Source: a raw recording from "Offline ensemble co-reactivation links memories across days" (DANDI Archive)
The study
The authors image neurons in mouse dorsal CA1 (hippocampus) with a head-mounted one-photon Miniscope through an implanted GRIN lens, alongside EEG/EMG. Mice explore a neutral chamber, receive weak or strong foot shocks in another chamber two days later, and are then tested in the shock, neutral and novel chambers; they are also imaged in the home cage. The study asks whether reactivation of neuron groups after learning links memories from different days.

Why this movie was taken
It is one of many recordings, covering the learning session; it was not chosen for what it shows and may be uneventful. Freely moving adult male wild-type mouse Ca_EEG2-1, AAV1-Syn-GCaMP6f (brighter when calcium rises). Left: fluorescence, vessels dark. Right: dF/F against each pixel's 25th percentile in this clip, -2.6% (black) to +36.7% (white); active neurons are bright spots, but brain movement can also outline vessels. The 1.5 mA shock, second of three, is at 14.8-16.8 s. Video-scored freezing: 1.5-2.3 s and short bouts between 35.6 and 57.7 s. Clip 0-57.75 s, 173 frames, each averaging 10 raw frames (about 0.33 s), so fast events are blurred. Pixels binned 2x2; no motion or bleaching correction; scale unknown.

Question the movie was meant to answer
Does CA1 activity change around a strong foot shock, and if so when, where and in which cells?

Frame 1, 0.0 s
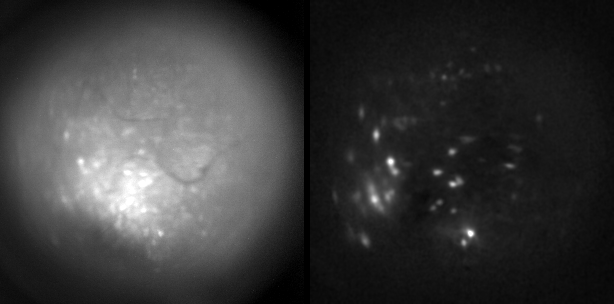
The CA1 neurons beneath this lens, probably mostly pyramidal cells, carry GCaMP6f under the pan-neuronal synapsin promoter, so interneurons may contribute too. When a cell fires, especially in a burst, calcium enters its soma and the indicator brightens, then fades over about a second, so each spot reports recent spiking. In other work, excitatory input from CA3 and entorhinal cortex, restrained by local inhibition, keeps CA1 firing sparse, with different small groups active as place, movement and arousal change. The shock at 14.8 s adds a strong aversive input, and the test is whether it recruits more cells, different cells, or silences those already active.

At the start, the mouse has already had one shock and CA1 is sparsely active: a few dozen compact, soma-sized spots exceed their own baselines while most of the field stays near baseline. The strongest are scattered, some in close pairs, with several clustered in and beside the region of high resting fluorescence. That raw brightness probably reflects dense expression or better focus rather than more firing. Dark vessels cross the tissue without matching outlines in dF/F, so brain displacement looks small here. The stretched spots toward the edge are probably somata distorted by the lens, not dendrites.

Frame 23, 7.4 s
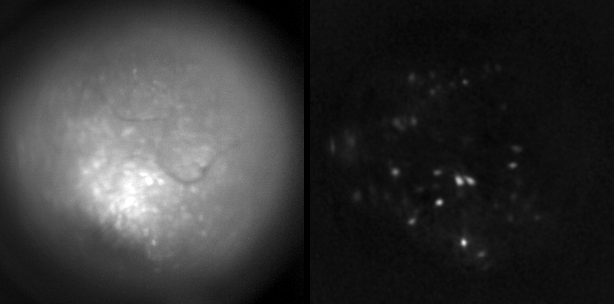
CA1 is passing activity from one small set of neurons to another, which sets the pre-shock baseline. The cluster active at 0 s beside the brightest tissue fades by 1.3 s, when a neuron above it flares, then dims by 2.4 s and is nearly at baseline by 3.7 s. This fits a short burst followed by calcium clearance. Two cells near the curved vessel flare at 2.4 s and fade similarly. One has a thin streak running from its soma, possibly a calcium-filled dendrite, though lens blur could also produce it.

One central neuron behaves differently, staying bright from 1.3 to 6.0 s before weakening. GCaMP6f decays too fast for one burst to explain this, so it probably kept firing or burst repeatedly. By 7.4 s most active cells are dim, but a neighbouring pair has brightened.

Changing position or input and local inhibition could drive this turnover. The brief freezing bout at 1.5-2.3 s brings no obvious field-wide silence. The shock response must exceed this spontaneous turnover.

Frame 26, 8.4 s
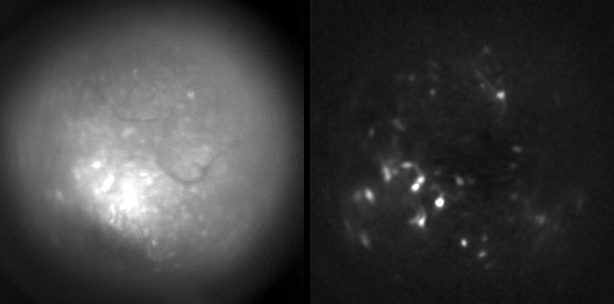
CA1 recruits a group of neurons almost together, more than six seconds before the shock, so this burst is spontaneous with respect to it. Several cells in and around the densely labelled region begin to brighten at 7.7 s, are strong by 8.1 s and remain so at 8.4 s. A round neuron already active beside them climbs with them, while the neighbouring pair from 7.4 s fades. Another neuron, far across the field, flares only at 8.4 s, so recruitment is staggered and not purely local.

Shared excitatory drive with brief disinhibition could produce this, perhaps during a sharp-wave ripple or a change in movement, but the images cannot tell which. Unmoved vessels and fading neighbours argue against brain displacement.

Curved, tapering processes now extend from several somata in different directions. This strengthens the dendrite interpretation over lens blur and suggests strong bursts with calcium entering dendrites. Clustered co-activation alone therefore cannot identify a shock response.

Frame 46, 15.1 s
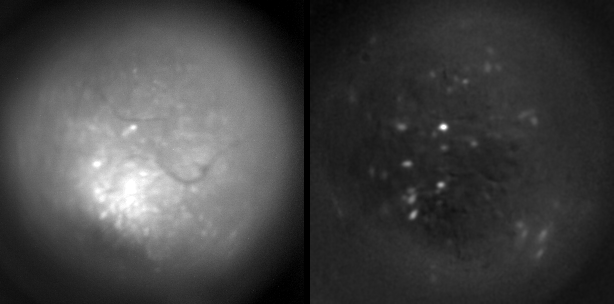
CA1 goes into the shock with its ordinary turnover, and the shock's first moments bring no mass recruitment. The group active at 8.4 s has mostly faded by 9.7 s, replaced by scattered neurons, with a weak glow of elongated cells at one tissue edge at 10.4-11.1 s. An oval soma at the edge of the densely labelled region stays bright to 11.8 s, then dims gradually, so it probably fired repeatedly. The two cells beside the curved vessel are bright together at 11.8 s. By 12.8 s a close pair and several other neurons flare, some with fine processes, probably calcium-filled dendrites; most are dimmer by 14.1 s, before the shock.

One neuron next to that fading pair then jumps from a faint signal at 14.4 s, still before the shock, so the shock cannot have caused its burst. At 15.1 s, about 0.3 s into the shock, it is level or just starting to fade, and most other cells are dimming with little to replace them. The tissue periphery is slightly brighter and the centre darker, with faint vessel-like edges, so brain movement or focus change is likelier than widespread excitation or inhibition. A response may still be developing.

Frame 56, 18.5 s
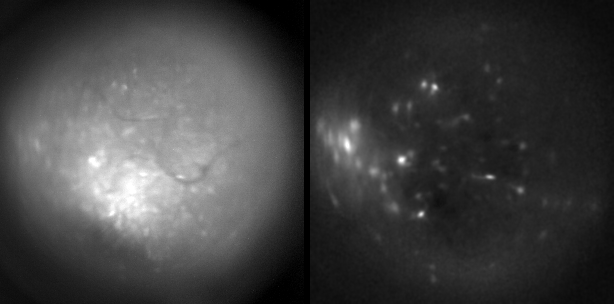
CA1 grows quieter during the shock: the neurons active just before it fade together, at about the pace of calcium clearance, and few new bursts replace them. Their mean signal drops by about four-fifths between 14.4 and 16.8 s, and from 16.1 to 18.1 s the summed cell signal is about half its lowest pre-shock value or less. A few cells near the far end of the curved vessel do flare at 16.5 s, one with a fine process. Vessels stay sharp, so defocus does not explain the lull; the peripheral brightening at 15.8 s reverses by 16.1 s and was probably movement.

A strong group response then follows shock offset. Elongated neurons near one tissue edge begin to rise at 17.5 s and blaze together at 18.5 s, brighter than at any earlier time, with a broad glow that neuropil, out-of-focus cells or a focus shift could give. Elsewhere a close pair, a soma beside the fading oval neuron and a cell with a fine process at the curved vessel also flare. Fewer strong cells are active than in the 8.4 s burst, but more start in a single frame.

Body movement peaks during the shock and is back to ordinary levels at 17-19 s, so running alone does not time this burst; arousal or release from inhibition could. In other work, an aversive air puff excites about 16% of dorsal CA1 pyramidal cells and suppresses about 24% (PMC10611787), and septal cholinergic input can activate dendrite-targeting interneurons (PMC10959371). No such inhibition is shown here.

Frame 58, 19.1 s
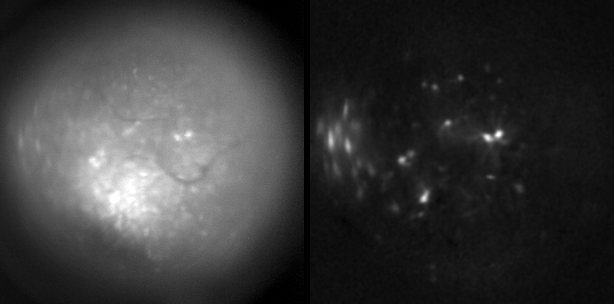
CA1's post-shock activity is turning over into a second set of neurons, rather than persisting in the first. Two adjacent neurons above the curved vessel, faint at 18.8 s, flare together at 19.1 s, brightly enough to stand out in raw fluorescence, and a thin process trails from one. A soma in the densely labelled region and one near the shorter vessel, with a curved process, brighten in the same frame. Such abrupt rises fit bursts, with calcium probably reaching dendrites; shared input could explain the pair's synchrony.

Meanwhile the first set dims: the upper close pair, the cell at the curved vessel and the soma beside the oval neuron all weaken. The edge group also declines, but several elongated cells stay bright and another appears among them, so firing there is probably staggered.

The broad glow drops sharply as those cells become more distinct. A focus shift may have contributed, so the glow is weak evidence for neuropil excitation.

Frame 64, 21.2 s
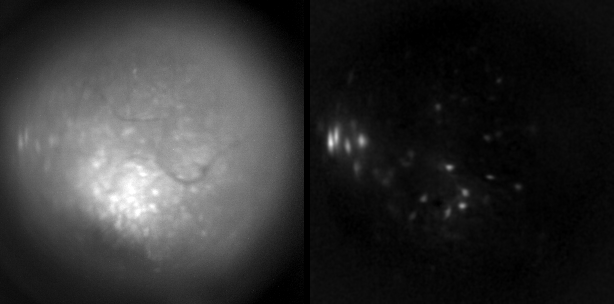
CA1's post-shock activity continues as a relay of staggered bursts, with the edge group re-recruited rather than simply fading. The pair above the curved vessel dims steadily from 19.5 s and is almost at baseline by 21.2 s, as expected when calcium clears after a burst. A neuron beside the curved vessel flares at 19.5 s and another at the vessel follows at 19.8 s, each with a thin process that is probably dendritic; both then fade.

At the tissue edge, one elongated neuron strengthens at 19.8 s. By 20.5 s its outer neighbours and a rounder cell rise together, peaking around 20.8 s, about 4 s after the shock. Repeated shared drive to these cells is a plausible cause, perhaps linked to movement or arousal.

Two neurons at the margin of the densely labelled region flare at 20.8 s, and more join nearby by 21.2 s. The dark, vessel-like texture at 19.5-19.8 s is probably brain movement, not inhibition.

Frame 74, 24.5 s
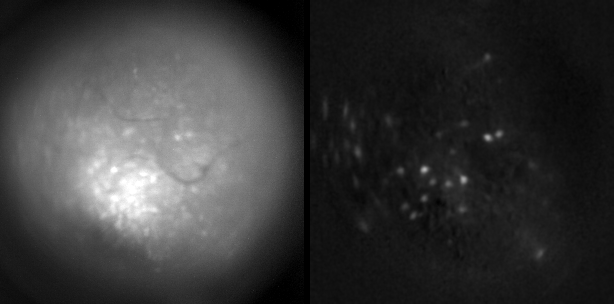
CA1's post-shock activity moves out of the edge group and into scattered neurons, about 5-8 s after the shock ended. The brightest edge neurons hold until 22.2 s, then fall sharply by 22.8 s. Different elongated neighbours glow more weakly, one rising at 23.5 s, and by 24.5 s the group is faint, so its strong drive has probably ended.

Meanwhile, two neurons at the margin of the densely labelled region, faint at 21.2 s, burst one after the other within about a third of a second and peak around 22.2 s. Fine processes, probably dendrites, fan from the upper cell. Both dim over the next two seconds, while a third neuron lower on the margin flares at 22.8 s and two others within the region at 23.8 s.

One neuron of the pair above the curved vessel climbs again from 22.8 to 23.5 s, and its partner joins by 24.5 s. Their near-synchrony at 19.1 s was therefore not fixed coupling; they can be recruited separately. The mottled texture at 24.5 s is probably movement. Summed cell signal is now slightly below its lowest pre-shock level, so nothing points to lasting elevation after the shock.

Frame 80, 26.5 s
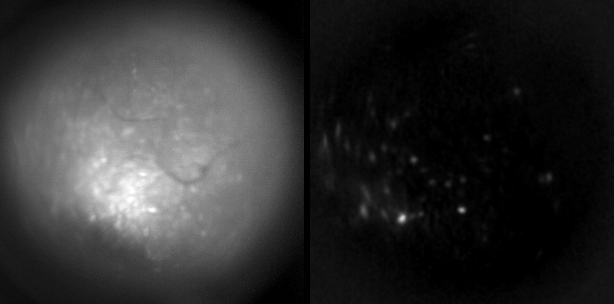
CA1 recruits a scattered group almost together about 8 s after the shock ends, breaking the low level just before it. Within one frame, at 24.8 s, neurons flare in the densely labelled region, above the curved vessel and at the far side of the field. The strongest, on the region's margin, was faint at 24.5 s; fine processes radiate from its soma, probably dendrites filled with calcium during a burst.

The newly firing cells are spread more widely than at the start of the 8.4 s burst, although the summed signal is no larger. Shared excitation, perhaps during a sharp-wave ripple or a movement change, could synchronise such distant cells, but its delay leaves the link to the shock uncertain.

Recruitment then becomes staggered. Two central neurons fade by 25.5 s as others brighten, including a neighbour of the far-side cell. The strongest neuron stays bright to 25.9 s, suggesting repeated firing, then dims. The edge group returns weakly at 26.2 s, and a lower-margin neuron flares at 26.5 s while most others fade.

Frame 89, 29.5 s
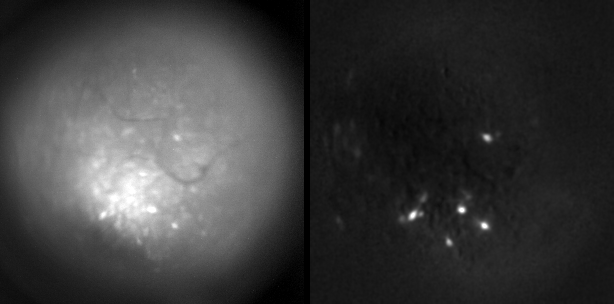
CA1 is now concentrating its activity in a few strongly bursting neurons, 10-13 s after the shock ended, instead of recruiting a broad group. As the 26.5 s cells fade, one neuron of the pair above the curved vessel flares by 27.5 s, along with a lower-margin cell, and both dim. The edge group returns only faintly. Another lower neuron bursts at 28.5 s and intensifies at 28.9 s, when a neuron in the densely labelled region joins it.

Processes radiate from the lower neuron, and the other sends out a process that forks, so dendrites are now much likelier than lens blur. They may be basal dendrites of pyramidal cells, loaded with calcium by bursting. By 29.5 s they have faded while the somata stay bright, perhaps because thin branches clear calcium faster, though a focus shift with the raised background could also hide them.

At 29.5 s the pair's other member is the bright one, again showing separate recruitment, and the 27.5 s lower-margin cell fires again. The delay leaves any link to the shock uncertain.

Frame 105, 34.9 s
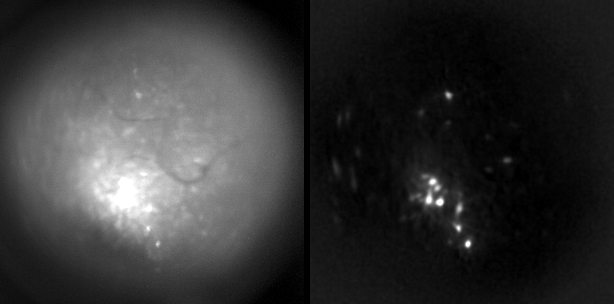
CA1 shifts from a widely scattered burst to a tight local one, 14-18 s after the shock ended. As the 29.5 s lower neurons fade, cells at the tissue edge fire again by 30.6 s, the brightest an outlying neuron that took no part in the burst just after the shock. By 31.2 s they are joined by distant neurons, including a strong far-side cell and two in the upper field with fine processes.

A soma in the densely labelled region then stays bright from 32.2 to 34.9 s, too long for one short burst, so it probably fired repeatedly. At 33.2 s a beaded process runs from it toward another bright soma. It could be a varicose dendrite, but overlapping processes or small cells could look similar. It has nearly gone by 34.9 s while the soma stays bright, supporting faster calcium clearance in thin branches.

At 34.9 s several neighbours and a chain of lower-margin neurons are bright with it, resembling the pre-shock 8.4 s burst. Shared local drive is plausible. Scored freezing starts 0.7 s later, but one coincidence cannot link them.

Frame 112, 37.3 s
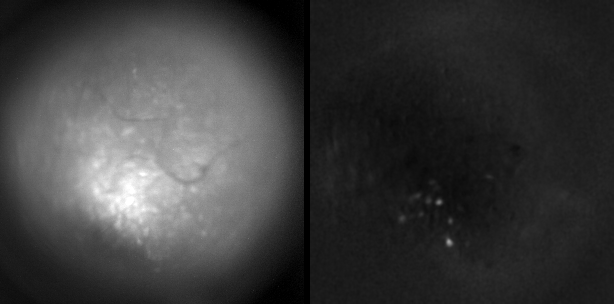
CA1's shared local burst ends and activity becomes sparser, with no renewed recruitment, around a half-second bout of scored freezing at 35.6-36.1 s. The cluster in the densely labelled region and the lower-margin chain already dim together at 35.3 s, before freezing starts, and continue fading smoothly. This fits calcium clearance after a common drive stopped, rather than silencing triggered by freezing. One round soma in the cluster fades more slowly, so it may have fired again or simply started with more calcium.

A few neurons still turn over: a soma between the cluster and the chain has flared by 36.3 s, then dims, while a lower-margin neighbour appears at 36.6 s and strengthens at 37.3 s. An elongated edge neuron brightens briefly at 36.6 s. By 36.9-37.3 s the summed cell signal is under a fifth of its lowest pre-shock level, so this lull is deeper than any before the shock. It also outlasts the freezing bout, so immobility alone does not explain it. The brighter periphery and darker centre at 36.9-37.3 s come without loss of vessel sharpness, so defocus is not hiding the cells.

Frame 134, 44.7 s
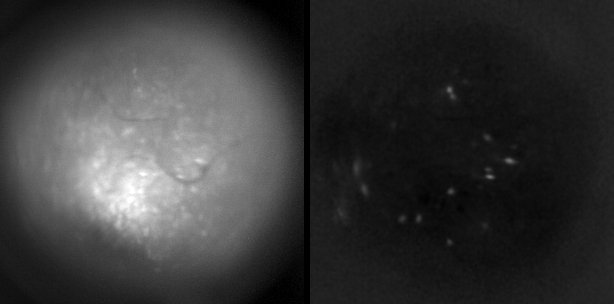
CA1 leaves its lull at 37.6 s and resumes staggered bursting, 21-28 s after the shock ended. A neuron on the margin of the densely labelled region bursts strongly at 37.6-37.9 s, together with several edge cells and one of two close neurons at the curved vessel. By 38.6 s, a neuron where the slowly fading soma lay bursts strongly. Processes spread from it in several directions, probably calcium-filled dendrites. They vanish by 39.6 s while the soma stays bright, again consistent with faster clearance in thin branches.

Edge cells flare again at 39.3-39.6 s, during a freezing bout scored at 38.8-39.7 s, and fade by 41.0 s. Firing while the mouse is immobile argues against locomotion as the only drive to this region. One outer cell is shared with the post-shock burst, but most of that burst's brightest cells stay near baseline. Of the two close neurons at the curved vessel, the lower leads at 37.9 s, the upper dominates at 38.6 s and they are similar by 39.6 s, so their inputs or excitability differ.

A different central soma peaks at 42.3 s alongside several far-side cells, while one lower-margin neuron is bright at 41.0 and 43.3 s but weaker between, suggesting repeated bursts. By 44.7 s, within another freezing bout, scattered cells remain modestly active, so freezing does not silence CA1 here.

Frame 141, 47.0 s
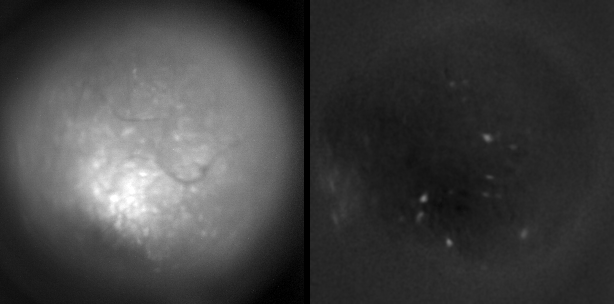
CA1 briefly concentrates its firing in a few strong cells 28-29 s after the shock ended, then returns to weaker, scattered turnover. At 45.3 s, two neighbouring neurons at the margin of the densely labelled region flare. The lower one was already modestly active, while its upper neighbour was near baseline. A distant neuron above the shorter vessel, beside the fading 44.7 s pair, rises in the same frame. Shared drive could link these cells, but chance overlap is possible with so few.

The upper neighbour and the distant neuron peak at 45.7 s as the lower neighbour already dims, so the bursts differ in timing or duration. Fine processes, probably dendrites, fan from the upper neighbour at 45.3 s and are gone by 46.3 s, while its soma fades smoothly through 47.0 s.

Other cells then take over: a soma near the curved vessel and one in the lower far field from 46.7 s, and a lower-margin neuron that dims, then fires again at 47.0 s. The darker centre and brighter periphery at 47.0 s probably reflect focus or movement, not inhibition.

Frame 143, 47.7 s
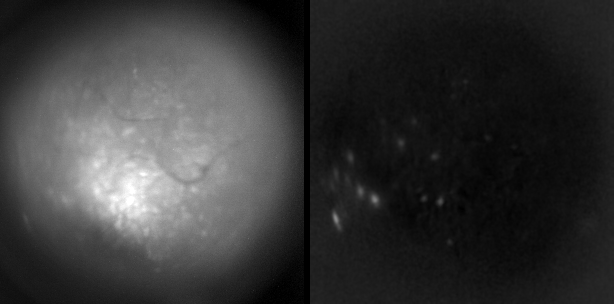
CA1 shifts its firing back to the tissue edge, about 30 s after the shock ended. At 47.0 s those cells give only a diffuse glow. By 47.3 s several elongated neurons are distinct, the outermost bright enough to show in raw fluorescence, and a rounder cell between them and the densely labelled region flares with them. At 47.7 s its neighbour joins, along with somata in the upper part of that region and one beside the fading 47.0 s soma. The edge pattern closely matches the one at 30.6-32 s and barely overlaps with the cells that blazed just after the shock. This edge therefore holds at least two sets of co-active cells rather than one recurring group, and shared drive with staggered recruitment is plausible within a set.

A neuron between the two vessels also flares at 47.3 s, with a row of faint spots leading toward the cell near the curved vessel. These could be small cells or a beaded process, and the row has gone by 47.7 s.

Cells on the far side fade meanwhile. Calcium clearance after bursts fits, but the field-wide darkening suggests a focus shift that may exaggerate their loss, so this is not evidence of inhibition.

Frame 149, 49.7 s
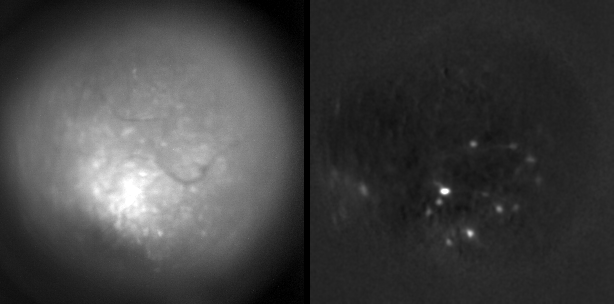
CA1 hands its firing from the edge group to neurons around the curved vessel and the densely labelled region, 31-33 s after the shock ended. As the edge cells fade, a soma within that region flares at 48.0 s, followed by several lower cells at 48.3 s. By 48.7 s recruitment has spread to a neuron above the vessel and an elongated far-side cell. Such distant, near-synchronous bursts suggest shared drive, perhaps a sharp-wave ripple or movement change.

Tapering processes, probably dendrites, extend from several of these somata, and most fade by 49.4 s as calcium clears. An oval neighbour of the first soma instead climbs from 48.7 to 49.4 s and stays intense, so it probably keeps bursting. A lower-margin neuron, bright at 48.3 s and dim for a second, fires again at 49.7 s, when one rounder edge-group cell also returns. Like the earlier late bursts, this one cannot be tied specifically to the shock.

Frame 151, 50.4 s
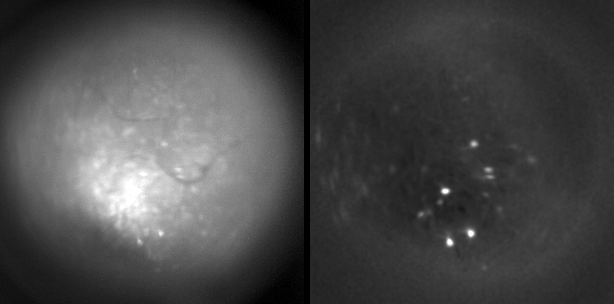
CA1 concentrates strong bursting in two lower-margin neurons, then recruits the two close neurons at the curved vessel, about 33 s after the shock ended. One margin neuron was already active at 49.7 s and its neighbour weak; both jump by 50.0 s, brightly enough to show in raw fluorescence, and stay intense at 50.4 s. Shared excitation could drive them together. Short processes around them and a longer one from a soma between the vessels, probably dendrites, are strongest at 50.0 s and weaken by 50.4 s, while the somata stay bright.

The two neurons at the vessel are the ones that changed dominance at 38.6-39.6 s, not the pair higher above it, which stays near baseline. The lower cell leads at 50.0 s with a thin process, and its partner overtakes it at 50.4 s. They thus share some drive but differ in timing or burst strength, as before. The oval neuron remains bright, consistent with continued firing, while edge cells return only weakly and fade. The raised periphery at 50.4 s probably reflects focus or movement, so it is not evidence of broad excitation. Nothing here ties the burst to the shock.

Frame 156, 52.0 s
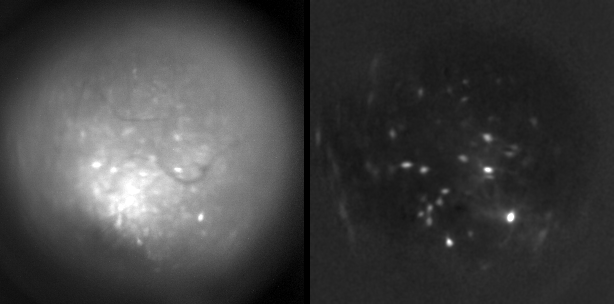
CA1 recruits a broad new group about 34 s after the shock ended, then re-engages a few cells in a second round of bursts. At 50.7 s, neurons flare together at the end of the curved vessel, in the upper part of the densely labelled region and between that region and the edge group. An elongated neighbour in the upper region and a far-side neuron strengthen at 51.0 s, so recruitment is near-synchronous but staggered. Shared drive is plausible. Most then fade smoothly, as calcium clearance predicts, and the oval neuron finally declines too, so its sustained firing has probably ended.

By 52.0 s the far-side neuron bursts again, more strongly, with fine processes, probably dendrites, spreading from its soma. The upper of the two close neurons at the curved vessel also refires, well ahead of its partner, and one neuron of the separate pair above the vessel fires without its neighbour. One lower-margin neuron has recovered while its neighbour stays dim. Recent co-activation therefore does not guarantee joint re-recruitment. The mottling at 51.0 s is probably movement, and nothing ties this burst to the shock.

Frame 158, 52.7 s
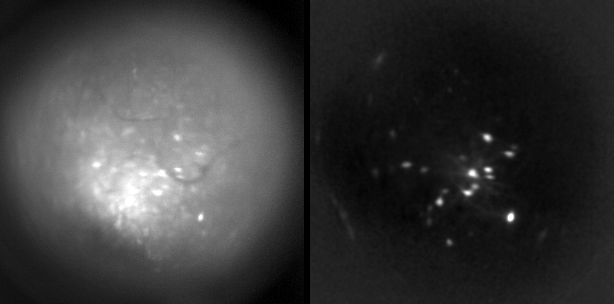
CA1 draws its firing into a tight cluster around the curved vessel, about 36 s after the shock ended, as activity elsewhere wanes. At 52.4 s, two adjacent neurons between the densely labelled region and the vessel, near baseline at 52.0 s, flare together. A soma on that region's margin, one neuron of the pair above the vessel and another cell nearer the vessel's far end strengthen with them. Of the two close neurons at the vessel, the lower now joins its already bright partner, so it was recruited late rather than left out of this round.

A neuron just beside those two then bursts at 52.7 s, rising from almost nothing within one frame, with processes, probably dendrites, fanning from its soma. This staggered local recruitment fits shared drive with different thresholds or inputs.

The far-side neuron stays intense while its processes fade, probably because it keeps firing weakly or its soma clears calcium slowly. The lower-margin and other outlying cells dim smoothly, though the darker background may exaggerate this, so inhibition is not shown.

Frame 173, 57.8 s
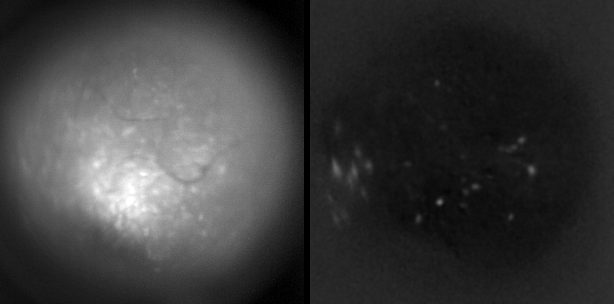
CA1 ends the clip with small, changing groups of neurons, 36-41 s after the shock ended. The cluster around the curved vessel fades together by 53.7 s, as calcium clearance predicts. By 54.4 s a different neuron beside it bursts with a soma in the densely labelled region that had been fading. Processes, probably dendrites, extend from that soma and are gone by 55.1 s, while it dims slowly. The far-side neuron dims until 54.7 s, fires again around 55.4 s, then fades, so its long brightness comes partly from repeated bursts.

An elongated edge neuron brightens at 56.1 s, more join at 57.1 s, and edge cells dominate at 57.8 s, mostly during scored freezing; few of them were bright just after the shock. A soma near the curved vessel lights a curved process at 57.1 s, then both dim as a neighbour brightens.

Across the clip, the clearest shock-timed changes are a brief lull during the shock and the strong rise of one set of edge cells just after it, not mass recruitment. Later lulls are as deep and later edge firing involves mostly other cells, so causation is unproven, and no lasting silencing is evident.

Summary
CA1 keeps most neurons quiet while small, changing groups fire. Bursts admit calcium that brightens GCaMP6f, then fades over about a second; excitation and local inhibition probably select the cells. Before the shock, firing turned over among scattered neurons, with a spontaneous clustered burst at 8.1-8.4 s; one neuron that was bright as the shock began had already fired at 14.4 s. During the shock (14.8-16.8 s) the active cells faded and few new ones fired, leaving a lull from 16.1 to 18.1 s. Elongated tissue-edge neurons began rising at 17.5 s and fired strongly together at 18.5 s. Activity then passed to the pair above the curved vessel at 19.1 s, while some edge cells stayed bright, and individual edge cells peaked near 20.8 s. Later bursts were scattered (24.8 s), local (34.9 s) or strong in a few cells (50.0 s). Another lull at 35.3-37.3 s began just before a short freezing bout, outlasted it and ended at 37.6 s. Edge cells fired again at 30.6, 39.6, 47.3 and 57.8 s, but these were mostly not the post-shock ones.

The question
Partly. Activity fell during the shock: from 16.1 to 18.1 s summed cell signal was about half its lowest pre-shock value or less, with vessels still sharp. It then rebounded in a set of edge cells, rising 0.7 s after offset and blazing at 18.5 s, and in the pair above the curved vessel at 19.1 s. Body movement peaked during the lull and had subsided by the rebound. Neither change is shown to be shock-specific: equally deep lulls occur at 27-28 and 36-37 s, and the same mouse shows comparable edge bursts and occasional deep lulls in neutral-chamber and home-cage recordings without shock. In other work, bulk CA1 calcium rises for 20 s after footshock (PMC10875141), and an air puff excites some dorsal CA1 pyramidal cells while suppressing more (PMC10611787). One uncorrected trial, with blurred fast events, cannot separate shock from arousal, movement or chance. Cell types are unknown, and neither learning nor memory linking is tested.

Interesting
1. The tissue edge holds several co-active sets, not one group. The pattern at 47.3 s closely matches that at 30.9 s but barely resembles those at 18.8 or 20.8 s, and edge cells fire at 39.6 s during freezing. They may share input, or the lens edge may mix signals. Repetition of one pattern is clear; a functional ensemble is uncertain. Motion-corrected source extraction, aligned to all three shocks and to shock-free periods, would test whether the post-shock set is reproducible.

2. Processes, probably dendrites, light up around bursting somata and fade first, as at 28.9-29.5 and 38.6-39.6 s. Thin branches may clear calcium faster, or focus may shift. I am fairly confident of the order but not its cause. Fast two-photon imaging of sparsely labelled neurons could separate these.

3. Two neighbouring pairs show loose coupling. The pair above the curved vessel fires together at 19.1 s but separately around 27.5 and 29.5 s; the two neurons lying against the vessel swap dominance at 37.9-38.6, 50.0-50.4 and 52.0-52.4 s. Partly shared input with different excitability is plausible; confidence is moderate. Longer recordings compared with shuffled timing would test their coupling, and EEG would show whether joint bursts follow particular brain states.

